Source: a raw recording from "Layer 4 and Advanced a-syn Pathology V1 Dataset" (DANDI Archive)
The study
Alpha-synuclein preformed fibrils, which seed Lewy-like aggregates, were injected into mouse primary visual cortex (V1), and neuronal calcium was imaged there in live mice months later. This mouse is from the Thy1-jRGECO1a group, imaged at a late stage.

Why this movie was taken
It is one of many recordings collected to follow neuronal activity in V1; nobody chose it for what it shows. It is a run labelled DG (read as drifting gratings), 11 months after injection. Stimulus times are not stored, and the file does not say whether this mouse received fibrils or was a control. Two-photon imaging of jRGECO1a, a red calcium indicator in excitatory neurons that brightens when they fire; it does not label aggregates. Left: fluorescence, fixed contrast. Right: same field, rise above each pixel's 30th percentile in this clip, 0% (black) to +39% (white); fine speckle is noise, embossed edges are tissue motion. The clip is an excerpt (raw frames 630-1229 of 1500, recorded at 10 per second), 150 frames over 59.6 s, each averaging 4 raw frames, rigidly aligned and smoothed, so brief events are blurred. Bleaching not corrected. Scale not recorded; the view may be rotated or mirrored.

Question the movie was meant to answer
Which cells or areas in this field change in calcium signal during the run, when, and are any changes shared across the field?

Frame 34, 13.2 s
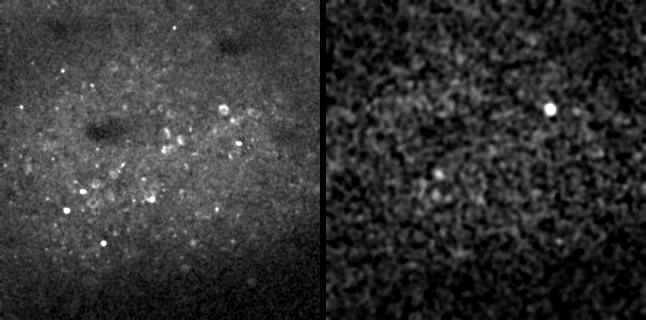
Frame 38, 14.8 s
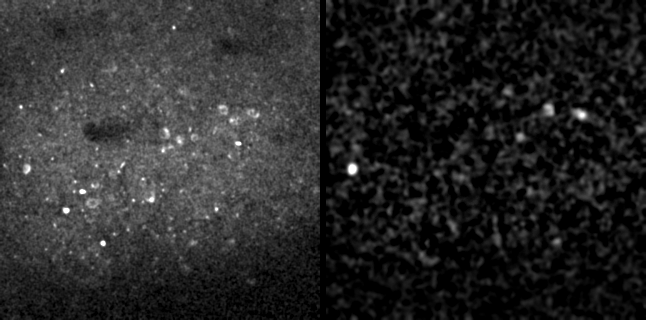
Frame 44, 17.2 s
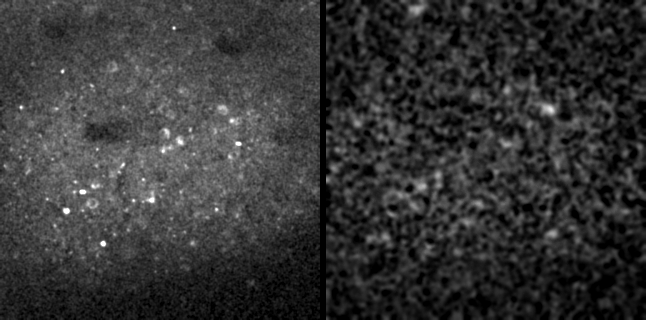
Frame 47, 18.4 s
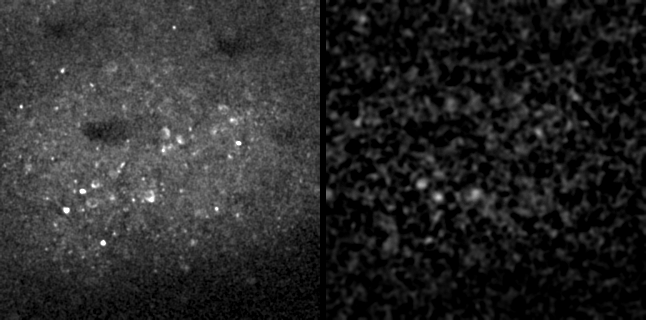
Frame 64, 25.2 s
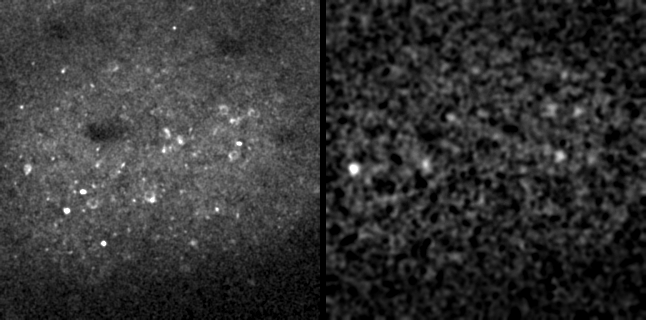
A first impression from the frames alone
The same multi-cell pattern seems to occur twice, about 20 s (five cycles) apart. At 13.6 s the upper-right ringed neuron, the ringed neuron among the left puncta and a faint spot at the far right edge are up together. By 14.8-15.2 s the left-edge neuron and a ring at the right of the upper-right group dominate. At 33.6-34.0 s the same three positions are up, and at 34.8-35.6 s the left-edge neuron and rightmost ring follow. The repeat is not exact: the left-edge neuron is already rising at 34.0 s and the upper-right neuron lasts longer. The notes said the right-hand cell differed each time, but the 14.8 s and 34.8 s positions agree to about one soma and the tissue was shifting at 34.8 s, so it may be one cell. Known biology: V1 ensembles recur when a stimulus repeats and can also recur spontaneously. Inference: the same grating was shown in both cycles, or an intrinsic ensemble was reactivated.

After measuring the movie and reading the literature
Partial repeat of a cell pattern, probably chance
Four of five named nerve cells in a mouse's visual cortex brightened together twice, 20 seconds apart, but the fifth was a different cell each time, and the recording cannot show that this was more than chance overlap of busy cells.

Two tests that the claim needs could not be run: alignment to stimulus direction (no log) and segmentation of the full raw recording (only an excerpt). A third, the any-pair population test, was run but would detect a repeat involving 40% of cells only 23% of the time. What follows is therefore a verdict on support, not a disproof.

The neurons of this field brighten on top of a shared rhythm of about 4 s (spectral peak 4.03 s), present in 3 of 4 other grating movies and not the one spontaneous movie; it is probably the stimulus cycle (inference).

Seen: 4 of 5 named positions recur. The upper-right ring, the left-puncta ring and the far-right spot rise at 13.6-14.0 s and again at 34.0 s, and the left-edge neuron peaks about half a second later both times (z 2.5-5.6). The fifth is two neighbouring structures about 5 px apart whose dominance switches; residual motion is 0.1 px. The triple is also up at about 2 s. All four pass in 3, 2 or 1 of 14 cycles at z thresholds of 2, 2.5 or 3.

Untested or unsupported: that the same grating or a stored ensemble returned. Across 26 responders the pair correlates at 0.22-0.27, rank 2 or 10 of 91 (family-wise p 0.42-0.99), and about zero without the named cells. Mean 20 s similarity is negative at all ten phase offsets. Against this reading, the pair ranks first in shared cells at several thresholds (any-pair p 0.06-0.84, single-pair p 0-0.02), four chosen cells meet more than shuffles predict (p 0.0007-0.035, circular because chosen for meeting), and an earlier frame-level test gave uncorrected p 0.016-0.028 in three of four ROI sets.

A lag that does stand out is 32 s: 6 of 6 pairs positive and p 0.001-0.002 across lags at the best offsets, but p about 0.15 at three offsets, and 0 of 5 other movies show it. Eight directions in fixed order would explain it and would make the two episodes different directions; this is inference.

Processing: averaging four frames and smoothing blur the clip to about 1 s, so order within an episode is coarse and separate events can look simultaneous; they cannot create transients in separated cells 20 s apart. The 60 s excerpt, though, leaves few cycles and could have made a chance overlap look special.

The best reading is that a few often-active neurons coincided. Recurring V1 ensembles are established (PMC8376248). No source paper was found, and nothing here bears on synuclein pathology.

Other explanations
1) Same grating in both cycles, about 18%. For: grating run, 4 s cycle, four shared cells, low power of the contrary test. Against: no 20 s lag excess, and nothing shared outside the named cells. The lag that does stand out is 32 s: 6 of 6 cycle pairs positive at three offsets, p over ten lags 0.001-0.002 there. This fits eight 4 s slots in fixed order (inferred), which would make the two episodes different directions. Limits: 32 s is not significant at offsets 7-9 (p 0.15-0.16; without named cells also at 5-6, 0.07-0.16), and it is absent from the other four grating movies, so shuffled order remains possible.
2) Intrinsic ensemble reactivated, about 12%. For: four cells in similar order. Against: post hoc choice, few cycles, no corrected excess over shuffles. Mechanism untested.
3) Motion, smoothing or display artefact, about 5%. Against: shifts <=0.4 px, reproducible footprints, neuropil subtraction.

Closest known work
Nearest: PMC8376248 (opened): awake mouse V1, recurring spontaneous and grating-evoked ensembles found with Jaccard similarity and shuffles. Same: co-active V1 cells recurring. Differs: 5 min sessions, a single grating direction per mouse, statistical validation, GCaMP6, no synuclein. Nothing is left as new beyond the setting (fibril-study mouse, jRGECO1a), whose injection status is unknown.
PMC6181368 (opened): Thy1-jRGECO1a V1 cells tuned to gratings in 8 directions, anaesthetised; no ensemble analysis in the passages read.
PMC8643497 (opened): synuclein fibril mice (striatal injection) with increased activity and synchrony in somatosensory cortex; no gratings.

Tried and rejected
One moved right-hand cell: rejected. A general 20 s schedule: no support with two nulls and ten phase offsets. A dataset-wide 32 s schedule: not supported; isolated peaks at 40 s (mouse 1215) or 48 s (mouse 1214) rest on two to four cycle pairs. Early frame-lag analysis gave 16-20 s z of about 2-3; its null did not remove each cell's cycle-locked mean, so the cycle-level test was preferred, but its result stands against my reading. Full 1500-frame raw segmentation, the reader's proposed test, could not be run: only a 600-frame excerpt, averaged by four, is available.

